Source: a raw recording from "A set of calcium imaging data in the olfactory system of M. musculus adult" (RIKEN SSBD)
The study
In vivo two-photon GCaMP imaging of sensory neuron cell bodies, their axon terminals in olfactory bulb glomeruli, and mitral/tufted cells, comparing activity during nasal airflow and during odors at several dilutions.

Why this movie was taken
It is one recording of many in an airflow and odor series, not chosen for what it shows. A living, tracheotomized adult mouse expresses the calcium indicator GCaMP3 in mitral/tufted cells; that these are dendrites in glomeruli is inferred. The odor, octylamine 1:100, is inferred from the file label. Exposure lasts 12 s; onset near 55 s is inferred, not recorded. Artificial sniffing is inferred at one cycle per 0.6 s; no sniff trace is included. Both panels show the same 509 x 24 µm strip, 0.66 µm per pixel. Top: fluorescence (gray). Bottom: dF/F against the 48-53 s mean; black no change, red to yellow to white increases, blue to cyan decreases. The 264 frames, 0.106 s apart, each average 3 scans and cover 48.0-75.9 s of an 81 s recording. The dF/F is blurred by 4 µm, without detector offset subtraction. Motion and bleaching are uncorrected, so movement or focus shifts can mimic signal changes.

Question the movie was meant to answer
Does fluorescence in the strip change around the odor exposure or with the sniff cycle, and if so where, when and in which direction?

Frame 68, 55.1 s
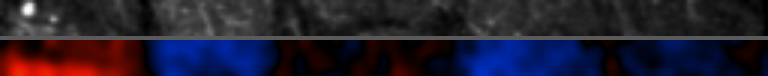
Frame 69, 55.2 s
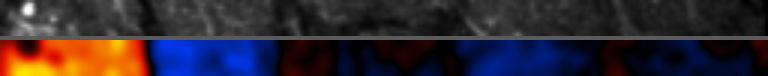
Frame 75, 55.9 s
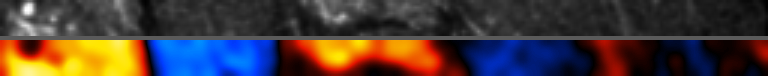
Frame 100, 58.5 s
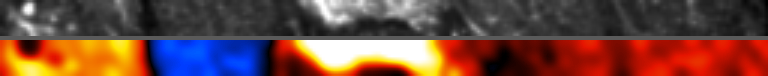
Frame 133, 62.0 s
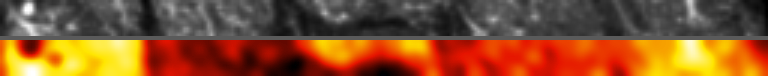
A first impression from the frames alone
Two adjacent tufts show part of their odor-onset state again after odor offset: one suppressed, the other excited, with both conditions lifted in the middle of the exposure. Seen in the frames and notes: the airflow-driven tuft falls from 55.2 s, returns to or above its mean at about 60.4-64.5 s, then drops again after 67 s. The second tuft is strongly excited at about 55.4-60 s, weak by about 63-66 s, and excited again in sniff pulses at 68.8-72 s. Inference: one hidden variable, such as octylamine concentration in the mucus, could set both tufts. Intermediate concentration would excite the second tuft and suppress its neighbor. High concentration would adapt, block or inhibit the second tuft and weakly excite the neighbor. A non-monotonic dose response would then be read out twice in one exposure. The order is a weakness: suppression returns before the second tuft is re-excited, whereas a simple retrace of falling concentration predicts the reverse. Recovery from receptor adaptation, or a flow change at both valve switches, remain alternatives.

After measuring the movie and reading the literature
Odor offset re-suppresses one tuft, re-excites its neighbor
In 4 of 4 recordings of one bulb strip in a mouse exposed to octylamine for 12 seconds, one patch of olfactory bulb dendrites dimmed at odor onset, recovered, and dimmed again at odor end, while its neighbor brightened strongly, faded, and brightened again about two to three seconds after odor end, but at a different point in the sniff cycle than before; the cause is untested.

The tests that would settle the cause, a weaker dilution, a blank valve switch, an odor trace and sensory-axon imaging, were not available. What follows separates what is seen from what is inferred, for one pair of tufts in one strip at one odor strength.

Seen: the sequence occurs in 4 of 4 trials. Tuft B loses nearly half its fluorescence at onset, rises to about a quarter above baseline after 8-9 s, and drops to a quarter below baseline within about a second of offset. Neighbor C rises more than fourfold, decays to +0.6 to +1.0, dips at offset and reaches +1.1 to +1.8 about two to three seconds after odor end. Where onset came 0.4 s late, so did the offset events. Averaging three scans per frame, display gamma, clipping and blur do not produce this: clipping touches 2% of C values or fewer, and only at the first peak, shifts stay near 1 um in all four trials, and neighbors change in opposite directions. Focus shifts cannot be measured.

Also seen: offset is not a replay of onset. B falls at once while C first dips, so the pair traces a loop. C's sniff pulses lie at about 125 ms at onset, 256 ms in mid-exposure and 300 ms after offset, relative to B's resting peak, in 4/4. Log scaling, unclipped pixels, sub-regions and injected signals leave this unchanged. Lags are modulo one 0.6 s cycle, so 'later' rests on the stepwise progression. Recovered B lags its resting rhythm by 38-50 ms, but tufts A and D also shift by up to 81 and 45 ms between some periods, so this smaller lag is weak evidence.

Inferred: I prefer separate consequences of offset (about 40%): B loses an odor-driven excitation that had masked lasting suppression, and C responds again as odor clears and adaptation or inhibition lifts. One measurement went against my first version. B and D rise and fall together early and at offset, but late in exposure B declines while D rises, in 4/4, so they do not share one excitation. In that same period and at offset B mirrors tuft E, which raises lateral inhibition to about 25%; yet B and E rise together earlier, and slow trends correlate easily. A concentration retrace combined with adaptation is not excluded; a retrace alone is disfavored by the loop and the phase.

The likely source paper could not be opened, so whether it plots this is unknown. The nearest paper opened, PMC13066794, reports post-odor responses of mouse glomeruli that are inverted at population level. What remains is a same-sign double response with a shifted sniff phase in one tuft: a new case of known offset dynamics, not a new principle.

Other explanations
R1. Single hidden variable (octylamine in mucus) retraced, both tufts non-monotonic (about 15% in simple form; with added adaptation it overlaps the preferred reading). For: in the three trials with clear separation B changes 0.2 s before C at onset, B's suppression outlasts C's response, and both change at both transitions. Against: loop not curve, C dips in B's trough, C's mid-exposure pulses do not come earlier as higher concentration alone would predict.
R2. Lateral inhibition driven by other tufts, notably E (about 25%, raised after). For: E jumps about 0.8 as A, B, C and D fall, 4/4; B and E are strongly anticorrelated late in exposure (r -0.92 to -0.97) and at offset (-0.98 to -1.0), 4/4. Against: B and E rise together at +4 to +8 s (r 0.98-1.0) and over the whole window E explains 5-16%; C rebounds while E is on its plateau. B and C are also anticorrelated at +4 to +8 s (r -0.97 to -1.0), which would fit B being released as C fades, but they correlate positively late and at offset. Over seconds-long windows trends give high r easily; none of these correlations shows cause.
R3. Depolarization block of sensory neurons relieved by washout (about 10%): fits rises of C and E after offset; not visible in this recording.
R4. Valve or flow-amplitude change (about 7%): sniff rhythm continues and effects differ by tuft, but without a blank switch it stays open.
R5. Motion, focus or display artefact (about 3%): opposite signs in neighbors, shifts near 1 um, 4/4; z not measurable.

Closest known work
Nearest: PMC13066794 (passages read). Mouse mitral/tufted glomeruli, awake, 4 odors: OFF responses persist for seconds, are anticorrelated with ON responses, and include suppression after offset and rebound. Same: glomerulus-specific post-odor changes. Differs: its population rule is inversion; here one tuft is suppressed at both transitions and one excited at both, separated by recovery, with a shifted sniff phase. Two tufts do not contradict that rule.
PMC11908152: non-monotonic concentration responses of mitral/tufted glomeruli, modelled by inhibition; separate concentrations, not time within one exposure.
PMC8059884: adapting, facilitating and suppressive glutamate drive; short odors.
PMC6397952: cells selective for concentration increments or decrements.
PMC3578271: juxtaglomerular OFF cells and rebound after inhibition.
PMC13116878, PMC7335155, PMC5890244: passages opened; background on airflow-driven activity, odor antagonism and sister-cell diversity.
Left as new, only as far as these passages go: same-sign double response in one exposure with a sniff-phase shift in the second.

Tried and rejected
Rejected: a single-curve B-C relation; B as a linear readout of C or E over the whole window; a shared B-D excitation as the full account of B (late exposure r negative 4/4); B mid-exposure as a plain return to rest. Artefact checks found no cause: motion, clipping and gamma, duplicate frames, loss of sniff rhythm.
Limits of the phase method: injected lags are biased by up to +16 ms in the post window. D is a usable clock control from rest to mid-exposure (8-13 ms) and rest to post (17-33 ms), but shifts 27-45 ms from rest to early exposure; A also shifts 74-81 ms from rest to mid with a noisy baseline. So phase shifts are not unique to B and C, and B's 38-50 ms is only moderately larger than these; C's 120-185 ms is well beyond them.
Could not be run: dilution, blank-switch, sensory-axon and z-motion tests. Mouse depolarization-block searches found no direct match.

